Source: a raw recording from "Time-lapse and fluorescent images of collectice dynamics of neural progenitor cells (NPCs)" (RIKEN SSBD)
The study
The authors grow dissociated neural progenitor cells from E14 ICR mouse embryos as a dense two-dimensional culture on laminin-coated glass, in DMEM/F12 with N2, bFGF and EGF. They examine how the elongated cells align and move, including around topological defects, points where the alignment direction is undefined (+1/2: comet-shaped pattern; -1/2: three-armed pattern).

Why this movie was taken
It is one of two single-defect movies, different crops of one tile scan, and shows the field around a +1/2 defect. The sign was inferred from cell orientation in the images; the archive's title gives the opposite sign. Nothing in the frames marks the defect. Left: widefield phase contrast. Right: the same field at the same time, H2B-mCherry marking nuclei in a stable line. Each panel is 589 µm square, 1.15 µm per pixel; 288 frames, 5 min apart, 0 to 23 h 55 min after imaging began. No drug or stimulus is recorded. Contrast is fixed per channel. Images are widefield, so overlapping cells are not separated in depth. Whole-panel fluorescence flicker probably comes from the lamp; whole-panel phase brightening in the first hours may also be optical.

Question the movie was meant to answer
How do cell alignment, movement and the distribution of nuclei around a +1/2 defect behave over about a day?

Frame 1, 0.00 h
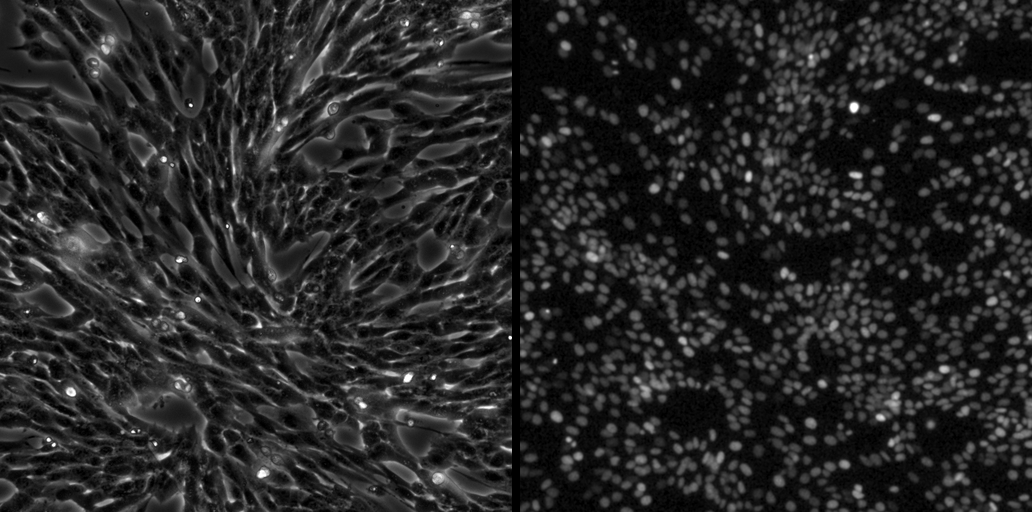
Neural progenitor cells from embryonic mouse brain grow here as a crowded sheet on laminin. Each cell is a spindle that adheres to the laminin and crawls along its long axis, and crowded neighbours tend to line up, so the population behaves like an active nematic: it has shared axes but no obligatory front or back. bFGF and EGF keep the progenitors proliferating, so density can change through both division and migration. In published work on such cultures, cells gather at +1/2 defects and leave -1/2 defects. The movie can test whether that happens here.

The sheet is already well ordered but not fully confluent. Spindles sweep diagonally past the left and lower sides of a central region, stand nearly upright above it, and fan out toward the upper right. This half-turn of the axis fits a +1/2 defect, its rounded head probably facing lower left and its tail upper right. H2B-mCherry shows mostly single oval nuclei, many lying along the local cell axis, with some denser clusters but no single mound at the core. Nucleus-free patches coincide with smooth openings between cells, so they are probably bare substrate. A few rounded, phase-bright cells may be dividing or dying. Motion cannot be judged yet.

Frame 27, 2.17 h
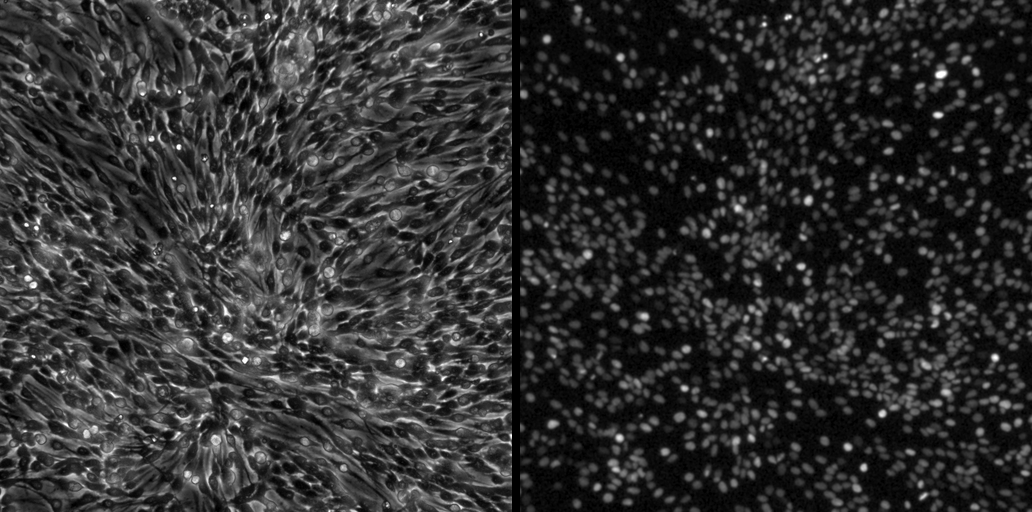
The progenitors close the sheet, probably by spreading and crawling across the exposed laminin. Most large openings, including those beside the core and below the diagonal band, shrink by 0.33 h and are covered by about 0.75 h; the upper-left one closes last. Tens of micrometres filled in under an hour is too fast for proliferation, so existing cells must have extended or moved in. What prompted it is unknown; recovery from handling is one guess.

Nucleus-poor lanes persist at the upper left and lower right, but elongated cell bodies now cover them, so missing nuclei no longer indicate bare substrate. More rounded cells are visible, a few paired as if dividing, though phase brightening may make them easier to see.

The half-turn in alignment survives closure, so the defect does not depend on a gap. The smaller fan that sharpens beneath the diagonal band is a second +1/2 pattern, with its head facing the first defect and its tail opening toward the lower left. Around the main core the H2B-mCherry signal rises by about a quarter relative to the whole field, but the nuclei form no mound, and one local rise does not yet establish lasting accumulation.

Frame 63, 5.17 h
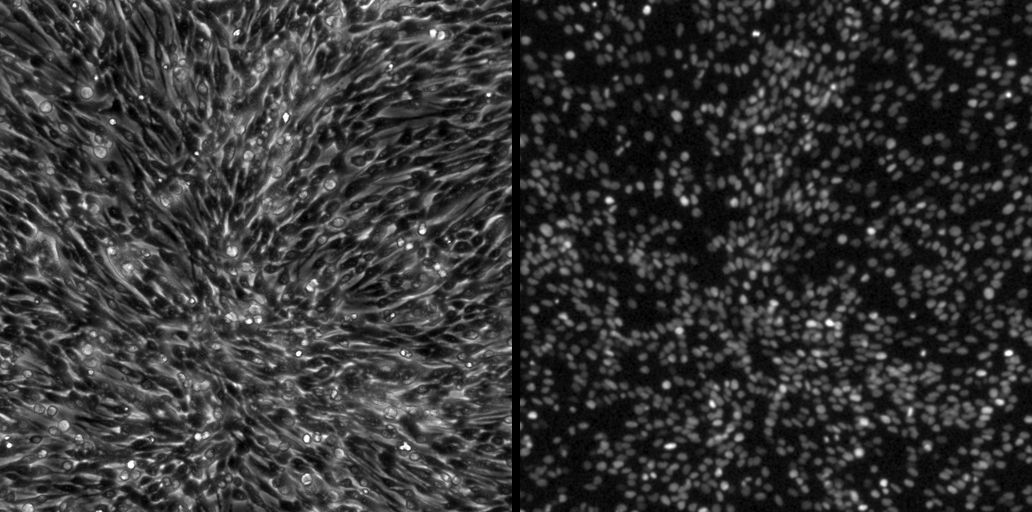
Progenitors are crowding beside and just below the defect's core, while the sheet stays ordered. From about 4.5 h a dense clump of H2B-mCherry nuclei forms at the core's lower right, and nuclei fill in below, but the core itself is no denser than at 2.17 h. In the upright column above the core, nuclei thin out near 3.2 h and refill from about 4 h into an almost continuous line of lengthened nuclei that follow the local cell axis. The column ends with almost the same share of the field's nuclei as at 2.17 h, so this is mostly turnover.

Cells in the column crawl both ways along the local axis. Until about 4 h the two directions nearly balance; afterward moves toward the core outnumber moves away nearly three to one, giving a mean drift of roughly 15 µm/h. A migration bias toward the core is therefore beginning. Compact, bright H2B bars suggest some mitosis, but division alone would hardly redraw the pattern in 3 h.

Cells do not all move inward: one exceptionally bright nucleus or pair, probably the same throughout, travels outward through the upper-right fan at roughly 60 µm/h from 2.17 to 3.67 h and then leaves the field.

The half-turn persists as cells turn over locally, while the smaller lower fan blurs. The tail still opens to the upper right; the dense column runs along its upright side.

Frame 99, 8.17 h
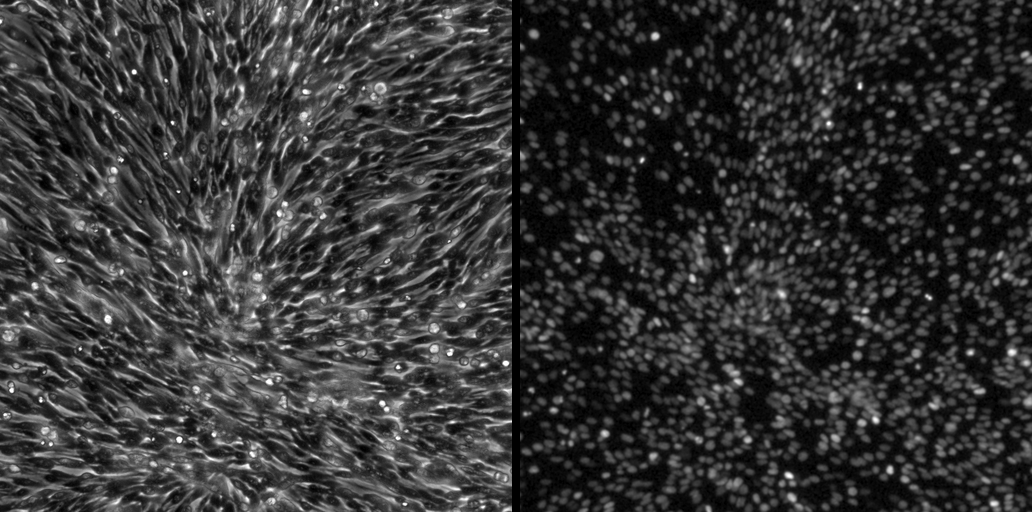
Progenitors are now gathering at the defect core itself. The crowd that lay beside the core shifts into it, and H2B-mCherry nuclei pack into a broad cluster there that is clear by about 7 h and persists at 8.17 h. Nuclei there look closer and hazier, and phase contrast shows a blurred patch of overlapping bodies, so some cells have probably begun to climb over one another. Widefield imaging cannot prove layering, and this is not yet a steep mound.

Cells also slide down the upright column of the tail, which loosens midway: its nuclei move toward the core about three times as often as away, with a mean drift near 15 µm/h, while those on the flanks show almost no net approach. In other work, progenitor cultures behave as an extensile nematic whose cells flow from a +1/2 defect's tail to its core and slow at the head (PMC10019763). Division adds cells, yet would not by itself favour the core.

Across the sheet, spindles become more slender and evenly parallel, as expected when crowding improves alignment. The half-turn sharpens, and its broad fan spans upward and upper right.

The lower fan, itself a +1/2 pattern, slides some 35–50 µm toward the bottom edge, away from the main core and tail first. An extensile defect should advance head first, so repulsion between like defects or stress from beyond the field is probably moving it. A separate dense patch at lower right shows that crowding is not exclusive to this defect.

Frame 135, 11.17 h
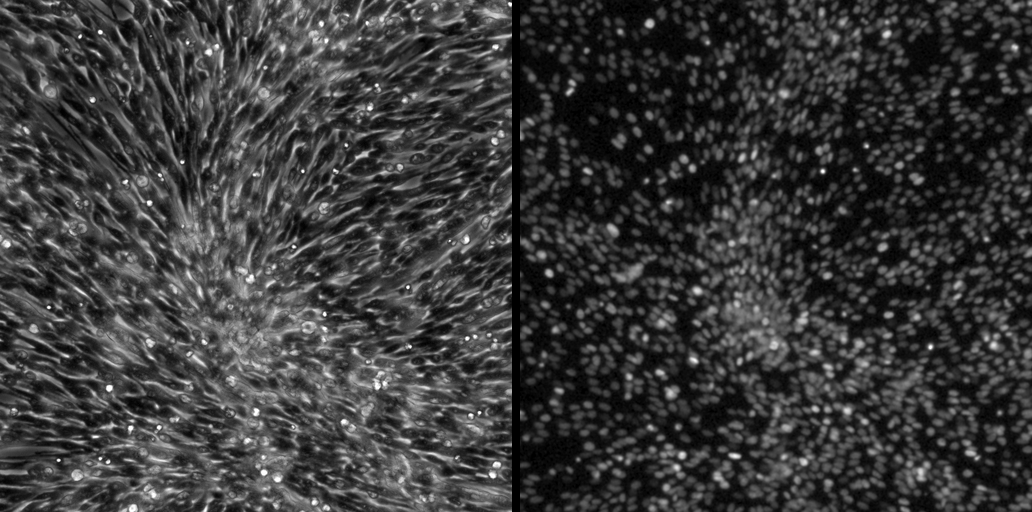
Progenitors are now piling up at the defect core, where a low mound is probably beginning to form. The gathering is nearly steady: the cluster of H2B-mCherry nuclei packs further to about 9.5 h, loosens only briefly near 9.75 h, then repacks from about 10.5 h and is densest at 11.17 h. There the spindle outlines dissolve into a hazy patch of overlapping bodies, which strengthens the case for cells climbing over one another, although widefield cannot prove layers.

Nuclei also thicken again along the tail just above the core, while its upper-left flank stays sparse. Progenitors stream in along this track: nuclei in the tail move toward the core about three times as often as away, with a mean drift of 20–25 µm/h, whereas those to the left, right and below show no net approach. Inflow is thus guided by the cell axes and comes from the tail side alone, matching the tail-to-core flow known for these cultures.

The core ends perhaps 20–30 µm farther toward the defect's head. That is the direction expected of an extensile +1/2 defect, but the core wanders nearly as far from hour to hour, so self-propulsion is not shown.

By contrast, the compact lower-right patch loses its dense centre and spreads, although the area as a whole stays as crowded as before. The lower fan is no longer distinct and has probably left the field.

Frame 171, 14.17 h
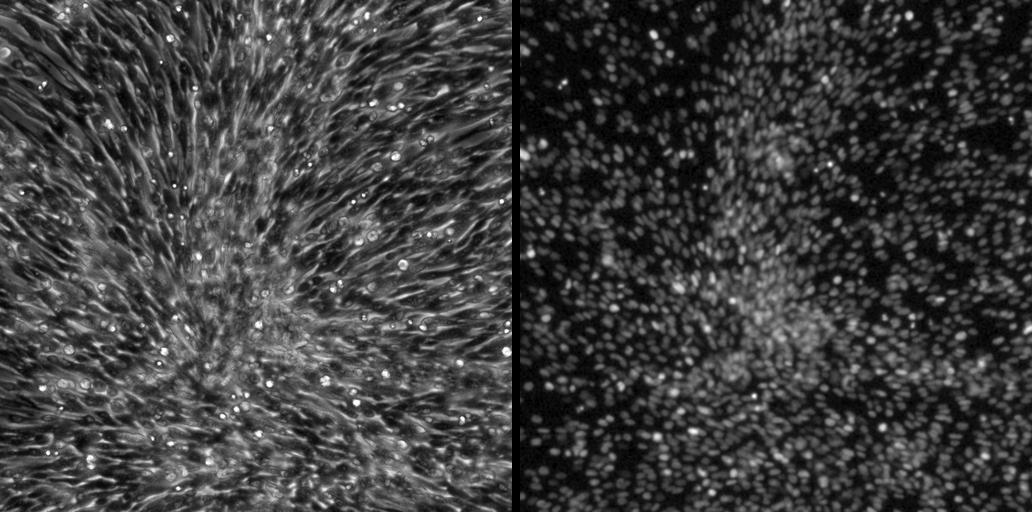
Progenitors now crowd the whole tail of the defect as well as its core. H2B-mCherry nuclei fill the tail from about 12.7 h, and by 13.2 h they form a nearly continuous column from the top of the field to the core, mostly elongated along the cell axis beside a sparse upper-left flank. Cells stream down this aligned track: nuclei in it move toward the core nearly four times as often as away, with a mean drift of about 20 µm/h. Some division probably adds to the column.

The core cluster loosens from about 12.2 to 13.5 h and repacks by 14.17 h, broader and offset toward the right flank. The signal over the whole core region falls only about 5% meanwhile, so cells rearrange within it more than they leave. Overlapping cell bodies spread over a wider hazy area, so any mound is widening more than steepening.

Crowding also blurs the defect's position. A tongue of upright cells reaches some 60–80 µm to the lower left of the densest nuclei, while on the right the spindles turn close beside the cluster. The core therefore cannot be fixed to one point, and no steady advance toward the head can be read; crowding may be resisting it. Below the core, cells lie in a flatter, more even band.

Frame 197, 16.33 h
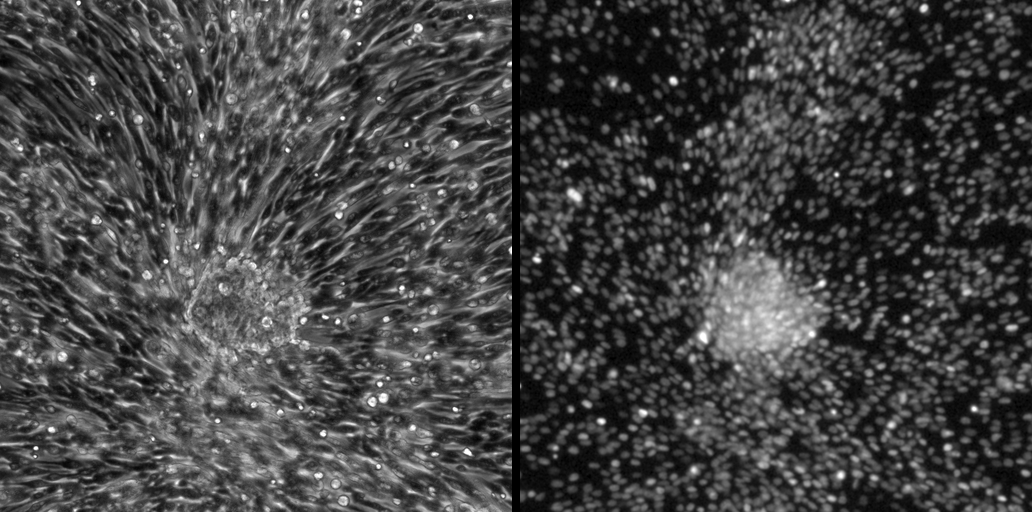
The progenitors now form a true mound at the defect core, turning a loose, shifting crowd into a compact aggregate. A small beaded patch at about 14.5 h grows through 15.25 h, gains a sharp edge by 15.58 h and rounds up by 16.33 h, roughly 140 by 115 µm. H2B-mCherry nuclei inside overlap into a bright haze while rounded cells stud the rim, so cells are very probably stacked several deep. The widening I described at 14.17 h has given way to steepening.

Two hours is too short for division to explain this. Nuclei thin along the tail just above the mound and on its right flank, and while tail cells keep streaming in, cells on the right flank begin to drift inward too, at about 15 µm/h from 15 h. Nearby cells are thus drawn in faster than they are replaced. Once crowded, cells may grip each other more strongly than laminin and contract together, though neither adhesion nor tension is visible here.

The mound forms at the densest nuclei, on the tail side of the tongue where spindles converged earlier. Spindles above and beside it point toward it, while those below still sweep past.

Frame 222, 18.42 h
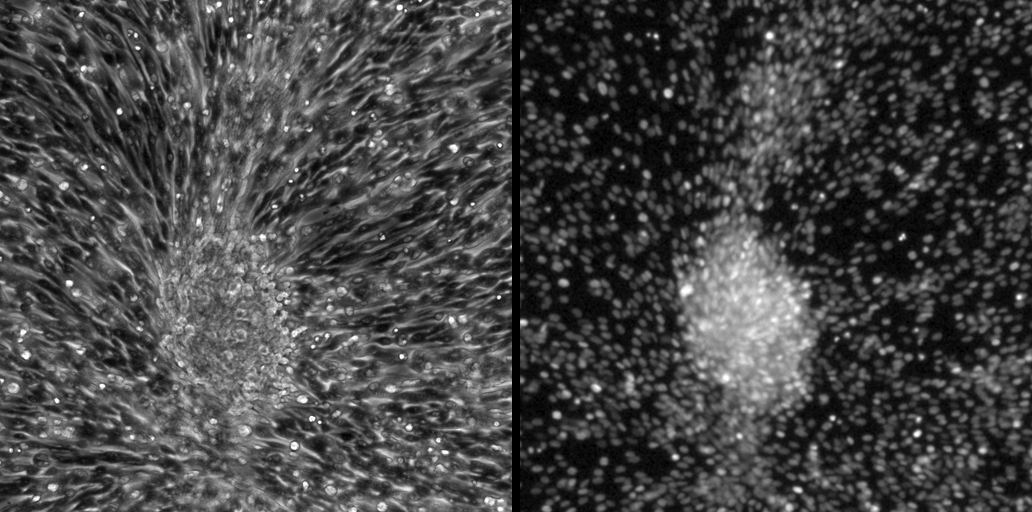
The mound keeps growing by taking in surrounding progenitors, and it lengthens along the tail–head direction. The dense H2B-mCherry region goes from about 140 by 115 µm to roughly 150 µm wide and 220 µm long. Its footprint about doubles in 2 h while its centre gets brighter, so recruitment must far outpace division.

The supply has changed: cells now converge from the tail and from both flanks. Before the mound formed, only the tail showed steady net inflow; by 17–18 h nuclei on the left, right and upper sides all drift inward at about 20–30 µm/h. One unusually bright nucleus or pair shows such a route, travelling from the upper-left flank along the local cell axis at roughly 100 µm/h, reaching the mound's edge near 18 h and stopping there. Cells may crawl, guided by spindles that point at the mound, or be pulled by it; the movie cannot tell which.

Below the mound, nuclei show little net approach, yet the head-side edge moves out about 55 µm, against 30 µm at the tail end, and loosely crowded cells there become part of it. The mound therefore spreads over or merges with cells on its head side more than it draws them in. Contraction into a ball, which I favoured at 16.33 h, is at most part of the process. Rounded cells now cover much of the mound, which hides the defect's exact core.

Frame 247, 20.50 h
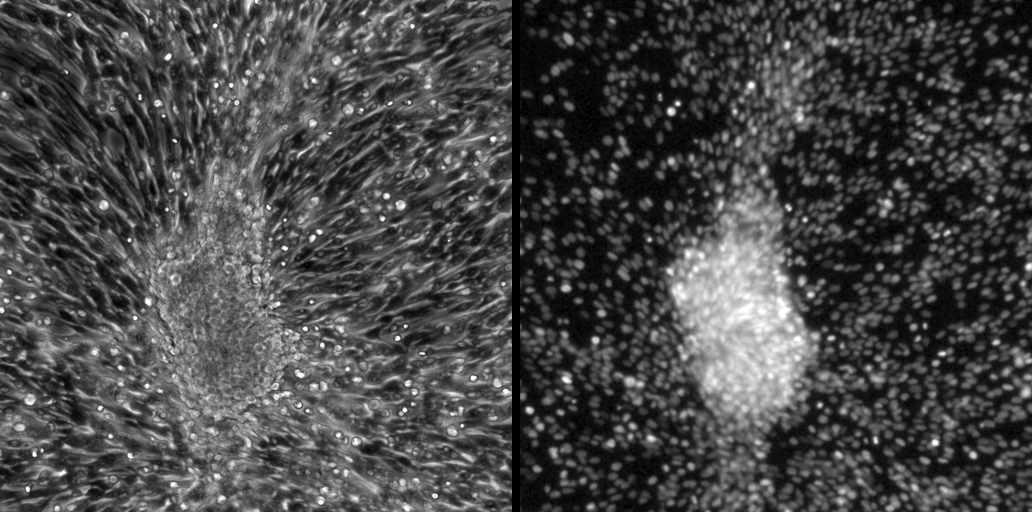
The mound now grows mainly at its tail end, because a crowd of progenitors travels down the tail and joins it. The H2B-mCherry density in the tail shifts toward the mound from 18.42 h, crosses the thin neck by about 19.8 h and forms a shoulder by 20.17 h, leaving sparser nuclei behind. Nuclei in the tail move toward the mound about six times as often as away, typically at 35–50 µm/h, so cells do stream inward along the aligned tail. The crowd itself covers roughly 120 µm in 1.5 h, about twice that pace, so it may be a group of fast cells or partly a travelling zone of crowding. The shoulder adds 40–55 µm, while the head-side edge advances only about 10 µm, so the growth at both ends that I described at 18.42 h is now one-sided. Cells from both flanks still drift inward.

Once there, cells seem to be held. The bright nuclear object stays at the rim within about 15 µm for 2 h. The main body scarcely widens but becomes brighter relative to nearby nuclei, and its interior looks smoother in phase contrast, so it is probably thickening and compacting, perhaps through cell–cell adhesion.

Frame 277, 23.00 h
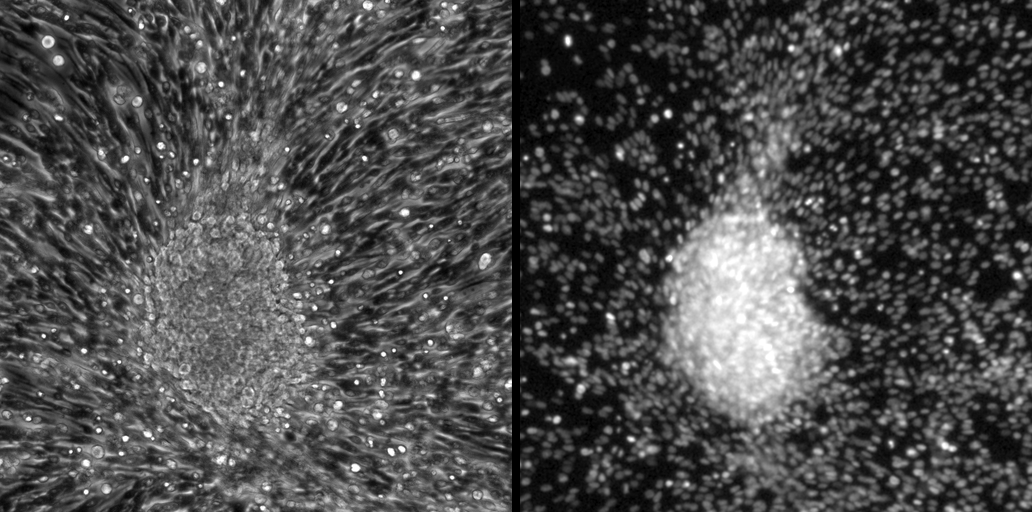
The mound now remodels while growing more slowly: it absorbs the shoulder of tail cells and rounds into a smooth ovoid. The narrow H2B-mCherry shoulder broadens into a dome by about 21.75 h, while the tail-side edge pulls back some 20–30 µm and the head-side edge stays nearly still. That edge then regains most of the loss by 23.00 h. The dense region's footprint grows by 15–20% over the interval, so the earlier elongation was partly a temporary stage of joining. Rounding would fit cohesive cells exchanging neighbours under tension, as in other cell aggregates, so the contraction I downplayed at 18.42 h probably matters again.

Supply continues but shifts sides. Cells keep converging from the right and upper right at about 20–25 µm/h, while inflow from the left fades to only a few µm/h by 23 h. The tail thins next to the mound around 21.75–22.17 h, then a denser group of nuclei closes this gap by 23.00 h, suggesting that progenitors arrive in pulses. A fainter fringe also gathers on the lower-right flank, from either recruitment or cells spreading from the rim.

Spindles still converge from above and both sides but sweep past below, so the half-turn survives around the mound.

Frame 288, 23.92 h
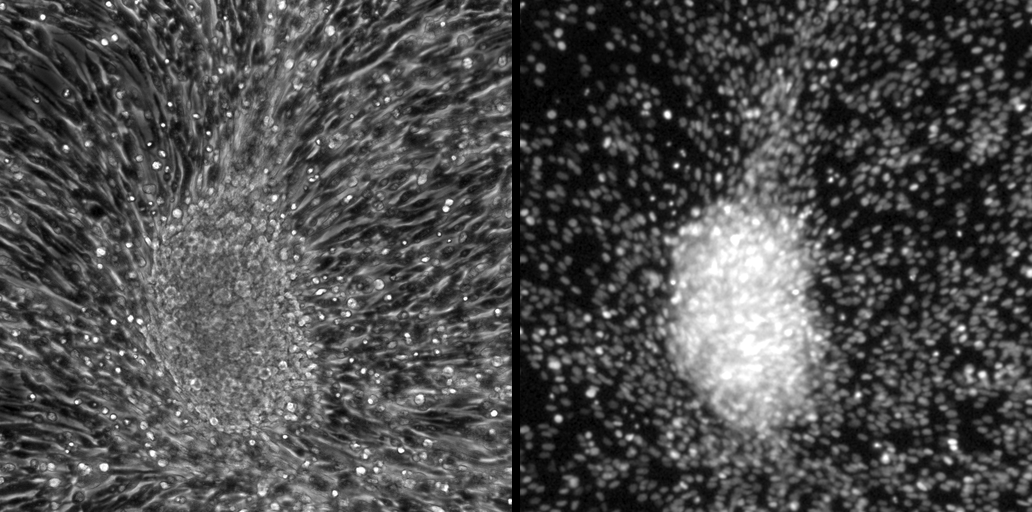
The mound takes in its latest arrivals and smooths its outline again, so recruitment and rounding appear to work as a cycle. At 23.00 h the H2B-mCherry region still tapers into the tail. By about 23.58 h this taper has become a broad, blunt dome, while a looser column of nuclei remains connected above it. The lower-right fringe also draws into the main body, which favours recruitment over the outward spreading I left open at 23.00 h. Cell–cell cohesion and tension probably even out such bumps, though neither is visible here. The head-side edge advances about 15 µm and the footprint gains about 8% in less than an hour, so growth has not stopped.

Over the day, an ordered sheet has kept its half-turn of alignment while progenitors gathered at the +1/2 defect, first as a loose crowd and then as a mound. Nuclear movement supports inflow as the main source: it came down the tail before the mound existed and from both flanks afterward, with division contributing an unmeasured share. In a companion movie of a -1/2 defect, the core stays at about half to two thirds of its field's average nuclear signal and no mound forms, so gathering is not a general result of growing dense. One defect of each sign still cannot show how general this is.

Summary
Neural progenitors crawl along their long axes and align with crowded neighbours, so the sheet acts as an active nematic. At 0 h it is ordered but gapped, and spreading cells close most openings by about 0.75 h. The half-turn in alignment, consistent with a +1/2 defect whose tail opens to the upper right, survives closure. A second +1/2 pattern below it slides out of view by about 9 h.

H2B-mCherry nuclei crowd beside the core by about 5 h and at the core by 7–8 h. From about 4 h, cells in the tail drift toward the core, at a mean of roughly 15 µm/h, rising to 20–25 µm/h by 8–14 h. The crowd is loose at first: its packing dips near 9.75 h and from 12.2 to 13.5 h, but the core region as a whole hardly loses nuclei. The core wanders by a few tens of micrometres, without a clear steady advance.

From about 14.5 h the crowd becomes a compact mound, rounded by 16.33 h. Cells then converge from both flanks as well as the tail. The mound roughly doubles its footprint by 18.42 h, takes in a shoulder of tail cells around 20–22 h, and ends as a smooth ovoid, roughly 170 by 260 µm, still connected to a column of tail cells. Inflow probably supplies most of it, with division contributing. Adhesion and tension probably hold and round it, but neither was visible.

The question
The movie answers most of it for this defect. Alignment is clear: spindles converge from above and both sides but sweep past below, and this half-turn persists from 0 to 23.92 h, although the mound later hides the core. Nuclear distribution is also clear: nuclei are scattered at 0 h, clustered at the core at 8.17 h, fill tail and core at 14.17 h, and form a dense mound at 20.50 and 23.92 h. Cells therefore accumulate at this defect.

Movement is bidirectional along the cell axis, with a net bias. In the tail, moves toward the core outnumber moves away about three to one from 4 to 14 h, matching the tail-to-core flow reported for extensile progenitor cultures (PMC10019763). After the mound forms, the flanks also flow inward at about 20 µm/h, while cells below show little approach. A companion -1/2 movie shows a sparse core and no mound. One defect of each sign cannot establish generality.

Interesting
1. Progenitors switch from a loose crowd to a lasting mound within about two hours (14.5–16.33 h), and inflow, until then confined mainly to the tail, appears on both flanks by 17–18 h. A density threshold might let cell–cell adhesion and contractility overcome attachment to laminin, so that the mound pulls on its neighbours. The switch and the new inflow are fairly certain, the cause a guess. Vary seeding density, block N-cadherin or myosin II, and image layers confocally.

2. Tail cells seem to reach the mound in pulses: its neck thins and refills (by 18, 19.8 and 23.00 h), and the mound then smooths. The clearest pulse moves at about 80 µm/h, roughly twice the usual pace of nuclei in the tail, so it may be fast cells or a travelling zone of crowding. I am moderately sure of the pattern but not of its regularity. Track sparsely labelled nuclei and make density kymographs along the tail across many defects.

3. Rounded cells cover the mound, replacing the spindle outlines seen before it formed. They may be progenitors losing laminin contact, dividing, dying or changing state. The shape change is clear, its meaning unknown. Stain for phospho-histone H3, cleaved caspase-3, Sox2 and neuronal markers, comparing mound with sheet.

